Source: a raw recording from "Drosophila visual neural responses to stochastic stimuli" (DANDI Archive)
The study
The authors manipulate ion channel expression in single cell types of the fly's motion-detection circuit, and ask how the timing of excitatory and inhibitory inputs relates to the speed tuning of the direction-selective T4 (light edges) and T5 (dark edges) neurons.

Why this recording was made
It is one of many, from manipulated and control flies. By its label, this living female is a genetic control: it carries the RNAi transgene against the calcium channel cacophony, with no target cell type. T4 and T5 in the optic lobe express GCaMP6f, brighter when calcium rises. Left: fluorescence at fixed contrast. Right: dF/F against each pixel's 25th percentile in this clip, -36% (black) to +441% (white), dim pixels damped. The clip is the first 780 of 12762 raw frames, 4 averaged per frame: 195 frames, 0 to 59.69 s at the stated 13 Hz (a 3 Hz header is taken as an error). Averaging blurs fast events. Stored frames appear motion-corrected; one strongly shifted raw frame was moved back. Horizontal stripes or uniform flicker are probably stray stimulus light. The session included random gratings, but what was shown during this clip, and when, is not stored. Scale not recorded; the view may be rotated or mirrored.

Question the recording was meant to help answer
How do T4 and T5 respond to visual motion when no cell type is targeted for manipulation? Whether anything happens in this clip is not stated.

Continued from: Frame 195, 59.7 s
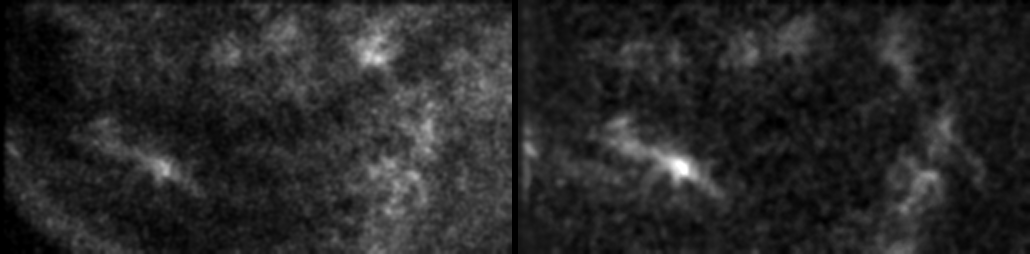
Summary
T4 and T5 compare differently timed inputs from neighbouring points in space and respond to motion in one preferred direction. Their GCaMP6f signal reports the calcium that follows. In this control fly, most processes stayed near rest most of the time, and activity came in bouts. A compact patch active at 0 s was at rest by 0.9 s. Travelling fronts then crossed the lower neuropil about every 12 s. Those at 11.1 to 12.9 s and 23.1 to 24.9 s moved away from the tissue edge, and those at 34.5 to 36.0 s and 46.5 to 48.0 s moved toward it. Each covered about a third of the field width per second, with related activity across the darker gap. At 9, 33 and 57 s a similar set of fixed groups lit up first, and the last bout ended at 59.7 s with the strand that had begun the sweep at 11 s. Successive columns were probably driven by passing edges, their calcium clearing between responses. Between bouts the cells were almost silent, apart from one cluster raised from about 19 to 22 s, a small paired patch and some strands.

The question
The movie answers this partly. It shows strong, local and usually brief T4/T5 responses that pass from group to group at a steady pace and recur in the same places. Four recordings from other control flies in this dataset show bouts in the same five periods, near 9, 24, 33, 46 and 57 s, and little activity between 2 and 8 s or near 30 s. Timing shared by separate flies makes a visual stimulus by far the likeliest cause of the main bouts.

Diffuse background light, probably from the screen, rises with the bouts at 9 and 33 s and falls with those at 24 and 47 s, in this fly and broadly in the others. Light edges driving T4 and dark edges driving T5 in turn would fit, but the label does not separate the two cell types, and stimulus direction and speed are not stored. Excitatory and inhibitory inputs were not recorded. The fronts all moved at similar rates, so speed tuning, and any effect of manipulation, cannot be judged from this clip.

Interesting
First, opposite sweeps used different strips. In the lower neuropil, fronts moving toward the tissue edge ran closer to the darker gap than fronts moving away, by about a sixth of the field height, and the upper neuropil showed a similar offset between sweeps. Lobula plate layers 1 and 2, and 3 and 4, prefer opposite directions (PMC5582866), so inner and outer strips would fit layers 2 and 3 against 1 and 4. Confidence is high for the offset, moderate for direction-tuned layers and low for their identity. Edges in known directions, with layers identified, would test it.

Second, parallel strands stayed bright while nearby terminals were quiet (13.8 to 16 s, 41.8 to 44 s). Calcium may outlast terminal activity in neurites, or belong to other cells. The resting texture beside them did not change measurably, which weakens a focus shift without excluding it. Confidence is low to moderate. Volumetric imaging with a calcium-insensitive marker would separate these.

Third, one cluster, crossed by the sweep at 12.6 s, was raised for about four seconds from 18.8 s, between sweeps, with no bout shared by the other flies at that time. Spontaneous or fly-specific drive could explain it. Confidence is high for the duration and low for the mechanism. Repeated trials, with and without the stimulus, would distinguish them.

